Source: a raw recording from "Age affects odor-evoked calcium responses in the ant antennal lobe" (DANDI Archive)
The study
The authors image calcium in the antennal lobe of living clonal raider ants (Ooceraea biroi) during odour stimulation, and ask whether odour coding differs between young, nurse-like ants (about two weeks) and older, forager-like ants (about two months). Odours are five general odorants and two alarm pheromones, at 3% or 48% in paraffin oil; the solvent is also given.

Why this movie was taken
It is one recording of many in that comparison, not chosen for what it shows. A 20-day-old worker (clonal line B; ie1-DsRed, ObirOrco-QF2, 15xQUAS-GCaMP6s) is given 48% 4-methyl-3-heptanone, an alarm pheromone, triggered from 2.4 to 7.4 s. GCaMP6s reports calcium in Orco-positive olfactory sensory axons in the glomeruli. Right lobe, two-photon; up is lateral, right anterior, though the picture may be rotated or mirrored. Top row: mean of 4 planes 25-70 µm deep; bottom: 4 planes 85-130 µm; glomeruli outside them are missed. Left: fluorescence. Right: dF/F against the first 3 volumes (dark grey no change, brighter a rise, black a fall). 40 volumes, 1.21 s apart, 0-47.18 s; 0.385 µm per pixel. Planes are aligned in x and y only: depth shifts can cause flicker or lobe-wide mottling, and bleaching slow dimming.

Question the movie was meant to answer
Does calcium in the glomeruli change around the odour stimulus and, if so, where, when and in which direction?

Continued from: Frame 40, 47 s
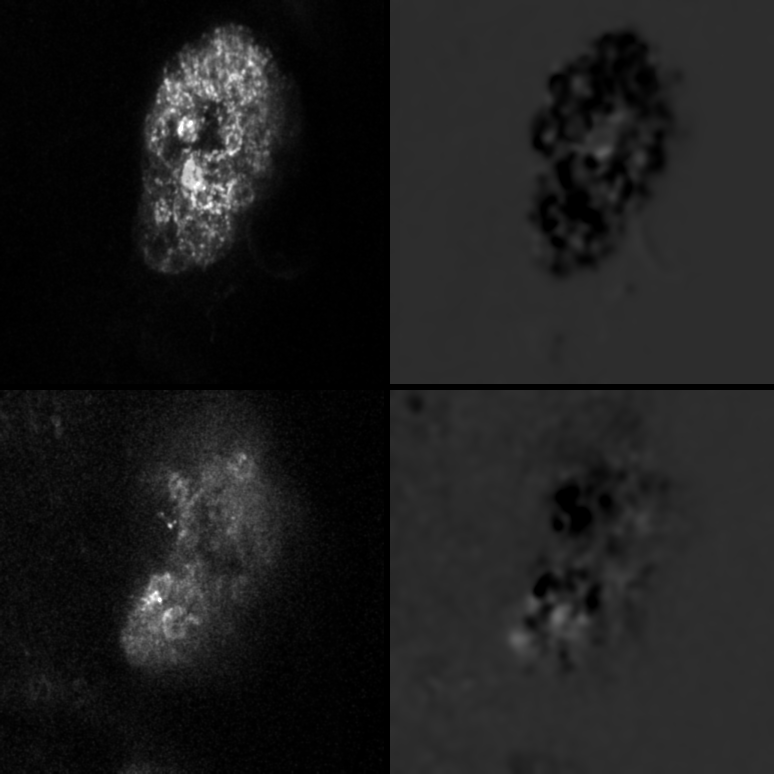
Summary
Olfactory sensory axons carry odour information from the antenna into glomeruli, where calcium entry at their terminals drives transmitter release onto projection and local neurons. GCaMP6s here reports that input. At rest (0 s) no glomerulus stood out in dF/F. The alarm pheromone then excited a small part of the lobe: a deep medial glomerulus, about 14 by 9 µm, rose by 5 s, peaked around 10 s, after the trigger ended at 7.4 s, and showed a bright axon shell around a dimmer core. A neighbouring site and the cluster's posteromedial edge rose more weakly. The neighbour faded faster after 10 s; the posterior edge shrank to a slowly declining spot. The main glomerulus fell steadily from its peak to roughly half by 22 s and about a third by 28 s, wavered without net loss to 34 s, and was near rest at 46-47 s. Its axons probably kept firing at a declining rate to lingering pheromone, then lost their drive and extruded calcium. Falls spread through the shallow lobe and stayed fixed in the deep lateral cluster without recovering, which fits tissue displacement plus bleaching better than inhibition; an ethanol recording of the same ant shows similar widespread, lasting falls.

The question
Yes, calcium changes with the odour, but the movie answers only partly. The clear part is a rise in one deep medial glomerulus, beginning within about 3 s of the trigger, maximal around 10 s, about half as strong at 22 s, weaker at 34 s and almost gone at 47 s. Raw fluorescence shows the same axon shell, which was not distinct at 0 s. Another recording of this ant with the same pheromone shows the same glomerulus rising by 5 s and peaking at 10 s, whereas with ethanol that place rises by no more than about 0.1 in dF/F, against about 2 here. A second, weaker rise just lateral to it at 7-10 s is likely but uncertain; in the repeat it is much weaker. Falls are real signal losses, but cannot be assigned to inhibition. Without the solvent recording and with some planes missing, this cannot establish full odour specificity, exclude other responders or reveal an age effect. Of two other young ants given the same odour, one shows a ring-shaped deep glomerulus responding and one shows no comparable rise in the imaged planes.

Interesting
1. The main glomerulus's input outlasts the trigger by tens of seconds, declining to half only about 12 s after its peak. The same ant's repeat is at least as slow, so this is not a fluke of one recording. Lingering odour, slow receptor shut-off or slow calcium clearance could prolong the alarm signal; in flies, strong odours also prolong sensory firing for reasons left open (PMC4994068). I am fairly sure of the persistence, not of its cause. Measuring odour at the antenna with a photoionisation detector, alongside antennal sensillum recordings, would separate these.

2. The activated glomerulus is brightest in its outer layer, but its relative calcium rise is about as large in the core, which was dimmer at rest. The shell therefore probably shows where sensory axons are dense rather than where they are more strongly driven; light from the shell also blurs into the core. In hornets, sensory axons enter through the glomerulus's outer rim (PMC5469875). I am fairly confident of the shell, less of its anatomy. Single-plane imaging, with axon and synapse labelling in fixed tissue, would test it.

3. The neighbouring site fades sooner than the main glomerulus. A less sensitive receptor population could help encode pheromone concentration, but scattered light or movement could contribute, so my confidence is low. Repeated trials at 3% and 48%, with solvent controls, three-dimensional registration and a calcium-independent reference label in the same axons, would show whether it is a separate glomerulus with a higher threshold.

